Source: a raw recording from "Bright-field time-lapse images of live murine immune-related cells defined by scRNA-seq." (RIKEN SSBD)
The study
The depositors filmed single live mouse cells in bright field, isolated each with an automated cell picker, and profiled it by single-cell RNA sequencing, which gave its type. One set covers three cell lines (T cell, leukemia, hematopoietic progenitor); the other covers primary CD4+ T, CD8+ T and B cells.

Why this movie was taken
It is one of many single-cell recordings that pair label-free images with a sequencing-defined type, and was not chosen for a particular event. This cell was typed as the hematopoietic progenitor line; the three lines were apparently imaged as a mixture (inferred from the file name). Greyscale transmitted light, Nikon Ti2-E, 20x objective, one focal plane, single panel. There is no fluorescent marker; brightness is optical contrast and depends on focus. 30 frames, 1 min apart, 0 to 29 min. The field is 32 x 32 µm, enlarged 4x to 0.08 µm per pixel, with fixed contrast and no averaging or dropped frames. The crop appears re-centred on the cell in each frame (inferred), so travel across the dish cannot be read. No treatment or control is recorded; medium, temperature and substrate are unknown.

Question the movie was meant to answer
What do the outline, surface and internal texture of a live cell of this type look like over about half an hour, and do they change?

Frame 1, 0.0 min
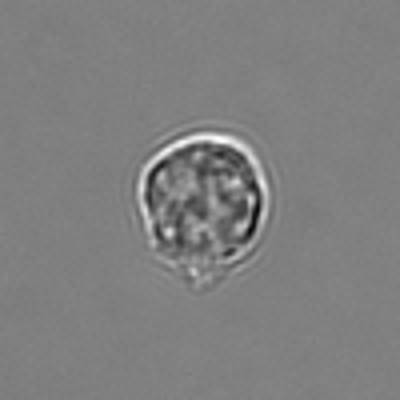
This is a single mouse hematopoietic progenitor-line cell, a non-adherent type that usually has a large nucleus and a thin layer of cytoplasm packed with mitochondria, vesicles and ribosomes. Under its membrane, a cortex of actin and myosin II sets the shape: even tension rounds the cell, while local actin assembly or contraction produces ruffles, blebs or, in polarised blood cells, a rear uropod. The recording asks how stable this outline and internal texture are over half an hour in a cell whose identity comes from sequencing.

At the start the cell is intact and nearly round, about 10 µm across, with a smooth, sharply refracting edge around most of its circumference, consistent with a cortex under tension and a sealed membrane. The cell is not fully symmetric, however: at one pole the smooth edge gives way to a small, granular, irregular projection about 2 µm long. This could be a uropod-like tail, a cluster of small blebs or ruffles, or attached debris; one frame cannot separate these, and re-centring hides any direction of travel. The mottled interior probably combines organelles and nuclear texture, but no nuclear boundary is clear. The cell shows no cleavage furrow, and neither gross swelling nor widespread blebbing suggests it is dying.

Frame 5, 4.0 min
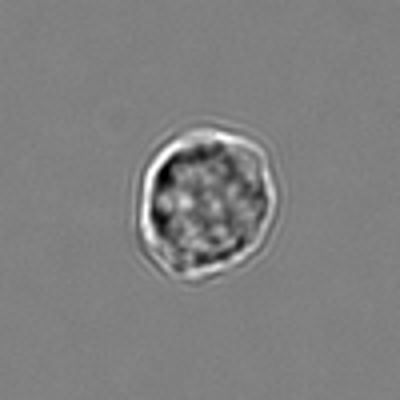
The progenitor is remodelling its surface from minute to minute, with different parts of the edge bulging and flattening in turn. The granular projection is gone within the first minute, replaced by a low, faint-edged bulge that spreads onto an adjacent flank. That flank is smooth again by 2 min, when the cell has broadened into a rounded diamond up to 12 µm wide, but a blunt, faint-edged patch over dark granular material now lies beside it. A small bump appears on the opposite side at 3 min, and by 4 min a paler, finely textured shoulder lies there, with a blunt corner across the cell.

Short-lived, shifting bulges fit local actin assembly or brief cortical weakening that lets cytoplasm push out before the cortex re-forms. The pale shoulder is probably organelle-poor cytoplasm, as in a bleb or broad ruffle. Losing the projection so quickly weakens the case for a stable uropod, though the cell may have rolled it out of view or shed attached debris. The internal pattern is also not recognisable from one minute to the next, so rolling, organelle movement and focus cannot be separated. The continuous edge argues against lysis.

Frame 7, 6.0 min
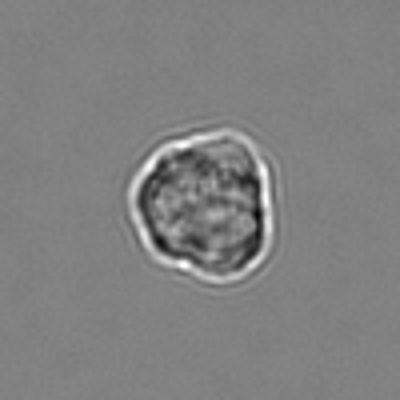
The progenitor keeps deforming its cortex, and it now holds several bulges at once instead of one dominant bump. By 5 min the pale shoulder has given way to a smooth, rounded flank, while a flank about a third of the way round carries a granular, faint-edged bulge, with a separate blunt corner farther on. By 6 min the site of that bulge is a smooth, sharp-edged lobe set off by a shallow notch, and a pale, finely textured lobe occupies the shoulder region again.

Probably the cortex yields or assembles actin in some patches while neighbouring patches stay stiff or contract, leaving notches between lobes. Overall size stays near 11 to 12 µm, which favours redistribution of cytoplasm over swelling. The bulge staying at one site while its edge sharpens fits a cortex re-forming beneath it. The return of a granular bulge makes shed debris a less necessary explanation for the first projection, although rolling could bring different faces into view and the faint edge may be partly out of focus. The notches are shallow and do not form a paired, deepening furrow, so nothing here indicates division.

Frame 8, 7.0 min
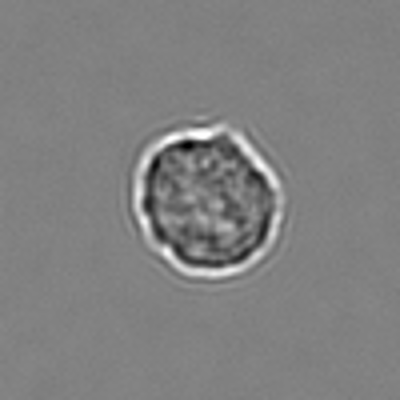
The progenitor is pulling most of its surface back toward a round shape, so the multi-lobed state lasted only a minute or two. The pale shoulder lobe has shrunk to a small pointed peak, and a nearly straight stretch of edge runs from it to a faint-edged, blunt corner on the neighbouring flank. The smooth lobe farther round has merged into a broad, even curve, though a shallow notch remains beside it.

Probably the cortex re-formed under the bulges and myosin drew them in. In other cells, blebs expand in 10 to 30 s and retract over 1 to 2 min (PMC4632591), so this pace fits. The peak could be the remnant of the pale lobe or a new small protrusion, and a one-minute interval cannot decide. The notch lies about 20° farther round the edge while the peak has not moved the same way, so turning of the whole cell in the plane of view cannot explain both; the notch has either shifted along the cortex or formed anew. The cell remains about 12 µm across, so it has changed shape without obvious swelling or shrinkage. The interior looks finer and more even, but rolling or focus could explain that.

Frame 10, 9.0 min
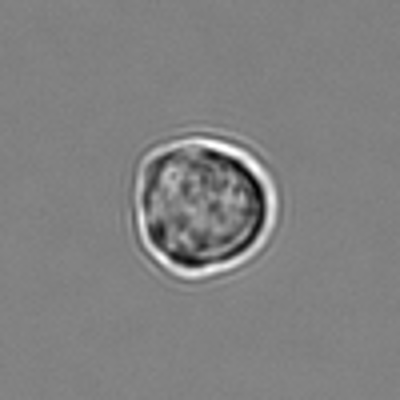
The progenitor completes its return to a smooth surface, but its cortex does not settle into an even sphere. By 8 min the pointed peak and the notch are gone, leaving an egg-like outline tapered at one pole. By 9 min that taper is blunter, and a low, faint-edged corner has formed on the flank across from a broad, evenly curved side. The brief life of the peak argues against a stable protrusion. Probably tension evened out over much of the cortex while a few weaker patches still gave way.

The interior briefly shows more structure: a pale curved band borders a rounded region at 8 min, and a thin arc runs just inside the curved side at 9 min. Either could mark part of the nuclear boundary, though the arc may be an optical fringe from the edge. The cell looks slightly smaller, about 11 µm across, but rolling or focus could account for this, so it is not evidence of volume loss.

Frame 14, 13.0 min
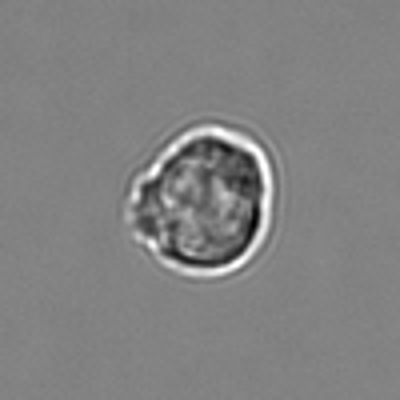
The progenitor resumes active surface remodelling, then gathers the irregularity at one pole. At 10 min its clearest protrusion is a small, thin-edged dome about 3 µm wide, the most bleb-like shape so far. It probably formed where membrane bulged over a weakened or detached patch of cortex. It is gone by 11 min, when the cell is polygonal with an overlapping, fold-like corner. By 12 min the edge is scalloped, and a small point on one side has lasted about a minute.

At 13 min most of the cortex is smooth and curved, while one flank carries a granular, knobbly projection about 2 µm long. This resembles the 0 min arrangement, so it is probably a recurring cell state rather than debris: clustered blebs or ruffles, or brief uropod-like polarisation. Rolling could still hide or reveal it. A pale curved boundary inside the cell body may mark part of the nucleus, with the projection outside it. The cell is again about 12 µm across, which weakens the earlier hint of shrinkage.

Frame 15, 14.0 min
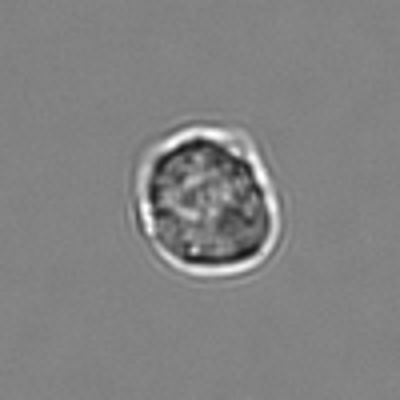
The progenitor draws in its granular projection within a minute, and its cortex now gives way at a different site. The flank that was knobbly at 13 min has a continuous, gently curved edge, although its rim there is still beaded and doubled, so the surface has not become fully smooth. A small, pale, thin-edged cap about 2 to 3 µm wide has appeared at a corner well round on the other side of the cell. The darker margin of the cell body continues beneath the cap. That fits a bleb, in which membrane and clear fluid lift off an underlying cortex, though a small ruffle seen edge-on could look similar.

Projections of this kind have now twice collapsed within a minute, as after 0 min, so short-lived blebs or ruffles are more likely than a maintained uropod, though the beaded rim may be residual folded membrane at the same site. Rolling remains possible, because the internal pattern has also changed and the curved boundary suggested as nuclear is no longer recognisable. The cell stays about 12 µm across with a sealed edge, so it is reshaping without evident volume change.

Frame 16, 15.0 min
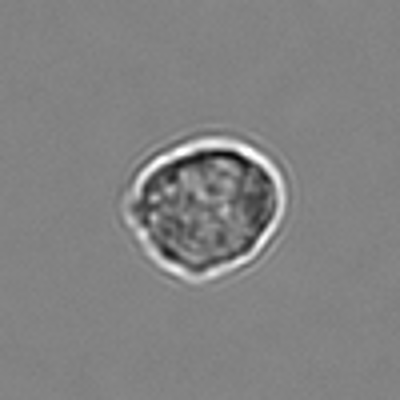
The progenitor has resorbed the pale cap within a minute, and its cortex now deforms at two other places. The corner that carried the cap is a smooth, evenly curved flank, which fits a bleb or small ruffle being drawn back in, although rolling could also have turned it out of view.

One site is a blunt point where two nearly straight stretches of edge meet, probably a local protrusion or a bend between cortical patches under different tension. The other is a faint-edged nub 1 to 2 µm across, on the same flank that bore the granular projection at 13 min and a beaded rim at 14 min. The same patch has therefore probably stayed weak or active for at least two minutes, withdrawing and pushing out again, unless the cell has turned by chance. Unlike the cap, the nub has dark material running into it from the cell body with no margin across its base, so cytoplasm probably fills it. A few bright granules lie just inside; they could be vesicles or lipid droplets, but focus affects their brightness. The cell remains about 12 µm across, so it is still reshaping without clear volume change.

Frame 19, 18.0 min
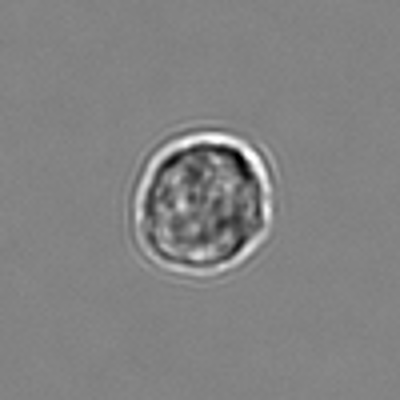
The progenitor draws in its protrusions and rounds up again over three minutes, leaving only one side still irregular. The nub is gone by 16 min, as expected if a small cytoplasm-filled protrusion retracted, although rolling could also have hidden it. The blunt point has broadened by then into the tapered end of a shield-shaped cell, and by 17 min it has merged into an even curve. Probably the cortex re-formed at these sites and tension spread more evenly.

The exception is a side that shows a low shoulder beside a slight kink at 16 min, a rounded bulge at 17 min and a small blunt corner next to a straight edge at 18 min. These lie at successive places, about 60° round the edge in all, while the tapered end kept its position from 15 to 16 min. Successive bulges at neighbouring sites, or a patch of weak or actin-rich cortex travelling along the edge, are therefore likelier than one fixed patch shrinking, although later turning of the cell cannot be excluded. The cell now spans about 11 µm; rounding into a taller shape could explain this without volume loss.

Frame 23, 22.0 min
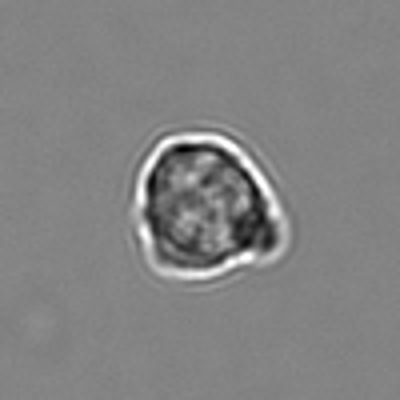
The progenitor breaks its rounded phase with new bulges, then builds its bluntest, darkest projection so far. By 19 min it has a stepped shoulder and, across the cell, a broad pale lobe behind a notch. By 20 min most of the edge is round again, except for a low lobe bounded by shallow notches. At 21 min the body is a smooth oval with a slight dent, and a faint, thin-edged bud about 1 to 2 µm across sits outside the sharp edge.

At 22 min a projection about 3 µm wide occupies roughly the bud's position, with dark material continuous with the cell body. The bud may have begun as a bleb that cytoplasm then filled, or the two may be separate, since rolling could also expose the projection. The straight flank leading to it and the notch on its other side suggest uneven cortical tension, perhaps brief polarisation. Elsewhere, a dark arc inside a pale margin could be the nuclear boundary or an older cortex beneath a low bulge.

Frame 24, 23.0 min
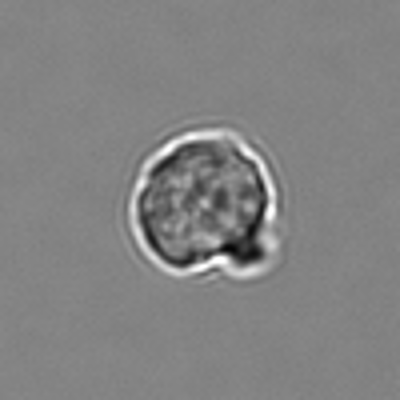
The progenitor keeps its dark projection for a second minute and sets it off more sharply as the rest of the body rounds up. The flank that ran straight into the projection at 22 min is now curved and meets it at an indentation, while the notch on the other side has deepened. The result is a compact knob about 3 µm wide, still joined to the body by dark material.

Probably cortical tension rounded the body and tightened around the knob's base, while the knob kept dense cytoplasm or folded membrane. The granular projection at 0 min was gone within a minute, and the one at 13 min collapsed within a minute and came back only as a small nub, so this one fits brief uropod-like polarisation better, although a slowly retracting bleb or slight rolling remains possible. The knob is far too small to be a daughter cell, and nothing shows it detaching.

The inner arc and pale margin are gone, which favours a passing low bulge or a focus effect over a stable nuclear boundary. Elsewhere, only a slight corner and shallow facets interrupt the edge.

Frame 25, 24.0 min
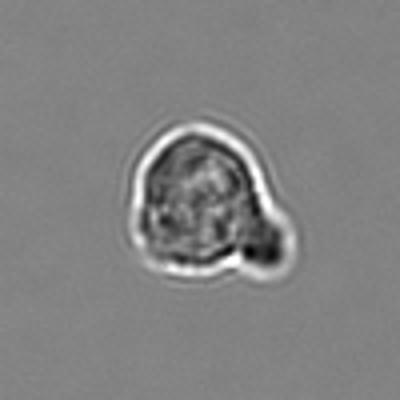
The progenitor pushes its knob farther out and opens it more broadly to the cell body, so the tightening around the base at 23 min did not lead to pinching off. The knob now reaches about 1.4 µm farther, nearly 3 µm beyond the body outline, and is about 4 µm wide, with a more complete bright edge. Grey, textured material runs into it along one flank, while two very dark spots remain near the sharp notch on its other side.

Probably cytoplasm, perhaps with organelles, is moving into the knob, driven by contraction of the body or drawn in as the cell polarises. The body fits this: it has gone from nearly round to a narrower dome, with a straighter flank sloping into the knob. A third minute of persistence strengthens the uropod-like reading over a simple bleb, but without visible travel the knob cannot be called a rear. Rolling could also have brought it into fuller profile. A faint-edged, blunt corner on the far side of the base shows that the cortex is still uneven elsewhere.

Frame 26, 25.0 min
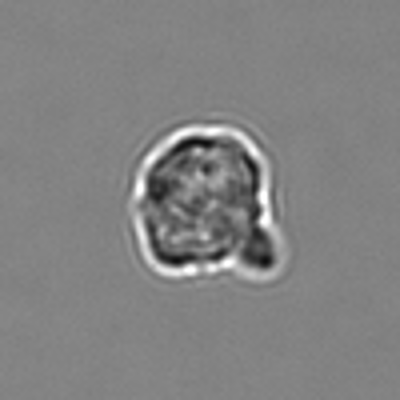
The progenitor has slightly drawn its knob back while the body fills out again, so the opening toward the cell body at 24 min was temporary. The knob's tip is only about 0.3 to 0.4 µm closer to the body, but its base is clearly narrower. The flank that sloped into it now drops steeply and meets it at an indentation, and the narrow dome has become broad and blunt.

Probably some cytoplasm has flowed back into the body as cortical tension shifted. Slight rolling could foreshorten the knob, but the knob has kept its direction to within about 10° and the internal pattern still partly matches that of the minute before after only a small turn, so a large roll is less likely. A fourth minute in the same place makes it the longest-lived protrusion so far, favouring a maintained, fluctuating uropod-like pole over a single bleb cycle. Two dark spots have given way to one near its tip, perhaps rearranged dense material.

Elsewhere, the blunt corner has smoothed, but a tiny kink interrupts the flank opposite the knob, so small cortical irregularities continue.

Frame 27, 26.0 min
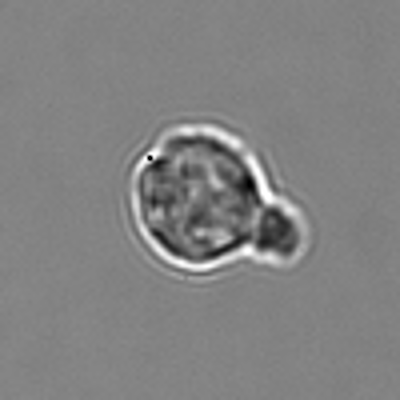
The progenitor pushes its knob out again, so the partial withdrawal at 25 min was a fluctuation, and it now has a clear body-and-tail shape. The dark, granular contents span about 3 to 4 µm, and both body flanks slope straight into the knob's base, while the opposite side is broadly curved.

Probably the cortex contracts around the body and base, pushing cytoplasm into the knob. Five minutes of persistence further favours a uropod-like pole over a simple bleb, although slight rolling could also bring the knob into fuller profile. It sits farther round the outline than before, fitting rotation of the whole cell or a shift of the pole.

A thin pale band now crosses the base between the knob and body contents. It could be a clear neck of cytoplasm, a constricted cortex or an optical fringe; the outer edge remains continuous, so it does not show detachment. The tiny kink is gone, but a shallow stepped notch lies nearly opposite the knob, so the cortex there is still uneven.

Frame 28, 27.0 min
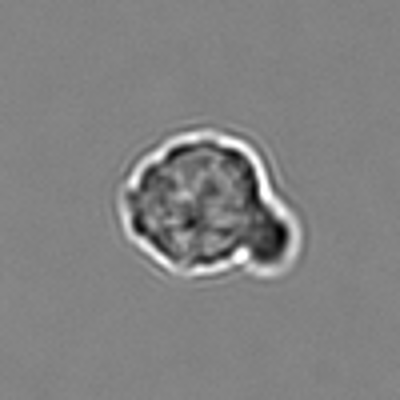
The progenitor reopens the base of its knob to the cell body as the knob shortens by about half a micrometre. The pale band that crossed the base at 26 min is gone, and grey, textured material now runs into the knob along one flank, while a sharp notch pinches the other side. Losing the band within a minute argues against a lasting constriction or the start of detachment. It was probably a brief clear neck or an optical fringe.

The cell passed through a similar one-sided opening at 24 min, so the base seems to alternate between narrow and broad, probably as contraction shifts around it and cytoplasm moves through, although slight rolling could also change the view. The knob is now smoother and blunter, with its darkest material at the tip. Its sixth minute further favours a maintained pole.

The body's edge has become less even: the curved side opposite the knob now has flat facets, a blunt corner and a small, faint-edged bulge where the dark margin is interrupted. Probably tension has become patchy again there, or actin is assembling locally, giving a small bleb or ruffle.

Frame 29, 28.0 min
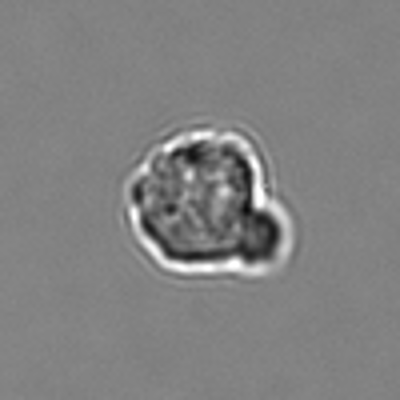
The progenitor draws its knob partly back and shifts the tightening at its base from one side to the other. The flank that sloped into the knob at 27 min now drops steeply to a sharp indentation, while the notch on the other side has opened into an almost straight edge. The knob is shorter by a little under 1 µm and rounder, and its dark contents now form a rim around a greyer centre instead of being concentrated at the tip.

Probably cortical contraction moved around the base while some cytoplasm returned to the body, as suggested at 25 min, though slight rolling could also swap which side looks notched. Its seventh minute still fits a fluctuating, uropod-like pole.

Opposite the knob, the small faint-edged bulge remains and now contains a dark patch, perhaps cytoplasm filling it. A shallow scalloped lobe has formed beside it, while the flank below has a smooth, continuous margin. The far side is therefore the most active part of the remaining edge. This could be locally weak cortex, or the beginnings of a front: polarised human CD34+ progenitors keep actin at the leading edge and the uropod at the rear (PMC2794375). Without labels or visible travel the two cannot be told apart.

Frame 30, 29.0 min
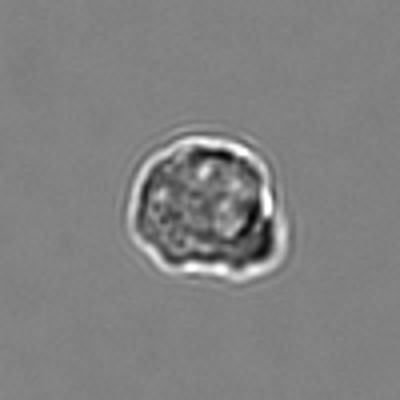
The progenitor draws its knob farther into the cell body in this last minute, leaving a broad, low shoulder at the same pole. The sharp indentation beside the knob has nearly filled in, and one continuous edge now runs around both. The shoulder still stands about 1.3 µm beyond the body outline, less than half the knob's greatest length at 26 min but much as far as the knob stood at 22 to 23 min. A thick dark arc still separates the shoulder from the rounded body. It may be cortex or folded membrane left at the former base, or part of the nuclear boundary.

Probably tension at the base relaxed and cytoplasm flowed back, as the third minute of steady shortening suggests, although rolling could also foreshorten the knob. The uropod-like pole is therefore receding, but the recording ends before it disappears.

On the far side, the bulge and scalloped lobe have given way to a smooth curve, while the previously smooth flank next to the knob is now wavy, so surface activity has moved again. The cell ends about 12 µm across with a sealed edge: over half an hour its outline has changed continually, without evident lysis or division. Its projected outline is nearly a tenth larger than before the knob formed, but flattening, tilt or focus could account for that, so volume cannot be judged.

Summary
This non-adherent progenitor takes its shape from a balance between cortical tension, which rounds it, and local cortical weakening or actin assembly, which lets cytoplasm bulge out. These mechanisms are inferred, since neither actin nor myosin is labelled. The cell starts nearly round with a granular projection (0 min), which is gone by 1 min. Shallow bulges then shift around its edge, leading to several lobes at 6 min and a rounder outline by 9 min. Remodelling continues with a bleb-like dome (10 min), another granular projection (13 min) and a pale cap (14 min). Each is drawn in within a minute, but a small nub returns at 15 min on the flank that bore the 13 min projection. The cell rounds up by 17–18 min, with one side still irregular. From 22 min it holds a dark knob, 3–4 µm wide, that reaches about 3 µm beyond the body at 26 min while its base narrows and widens, probably as cytoplasm moves in and out. It then shortens steadily to a broad shoulder, still present at 29 min. The edge shows no break that would suggest lysis, and the cell does not divide.

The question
The movie answers partly. It clearly shows that this cell's outline and surface change: granular projection at 0 min, smooth but uneven at 9 min, nearly round at 18 min, knobbed at 25 min and broad-shouldered with a wavy flank at 29 min. The body stays about 10–12 µm across, and the whole cell reaches roughly 14–16 µm when the knob is longest. Projected area is about a tenth larger in the knobbed phase, which knob, flattening or focus could explain, so volume is not measured. The internal texture is mottled and mostly not recognisable a minute later, so rolling, focus and organelle movement cannot be separated, and no nuclear boundary can be followed. In three other cells of the line recorded the same way, two stay rounder with shallow bumps and one holds a granular tail for about ten minutes. Restless surfaces therefore occur in this line, but their extent varies from cell to cell, and a leukemia-line cell keeps a similar knob, so the knob does not identify the type. For this cell, a single image would be a poor sample of its range of shapes.

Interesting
1. The cell makes protrusions with different lifetimes: most change or vanish within one or two minutes, but the knob keeps its place, within about 20°, for at least seven and is still receding at the end. This could mean blebs or ruffles versus uropod-like polarisation. Cultured human CD34+ progenitors do form uropods containing moesin, CD43 and CD44 (PMC2794375). The persistence is clear; the identity is uncertain. Labelled F-actin, myosin II and CD44, with a wider field to show travel, would test it.

2. The knob lengthens at 24 and 26 min, shortens slightly at 25 min and steadily from 27 to 29 min, while the indentation at its base changes sides. Shifting contraction may pump cytoplasm through the neck; in neutrophils, RhoA and myosin II drive uropod retraction (PMC3808352). I am moderately sure of the length changes, less sure of flow, because rolling could mimic it. Fast 3D imaging with labelled myosin and organelles, with and without blebbistatin, would test this.

3. Before the knob, the roughness of the outline rises and falls from minute to minute with no repeating period, so these frames give no sign of a slow contractile rhythm. The clear change is a switch from shifting bulges to one dominant pole at 22 min. This could be spontaneous symmetry breaking or a response to an unseen contact. One switch in one cell cannot decide; recording many cells for hours with a RhoA activity sensor would show whether such switches recur.

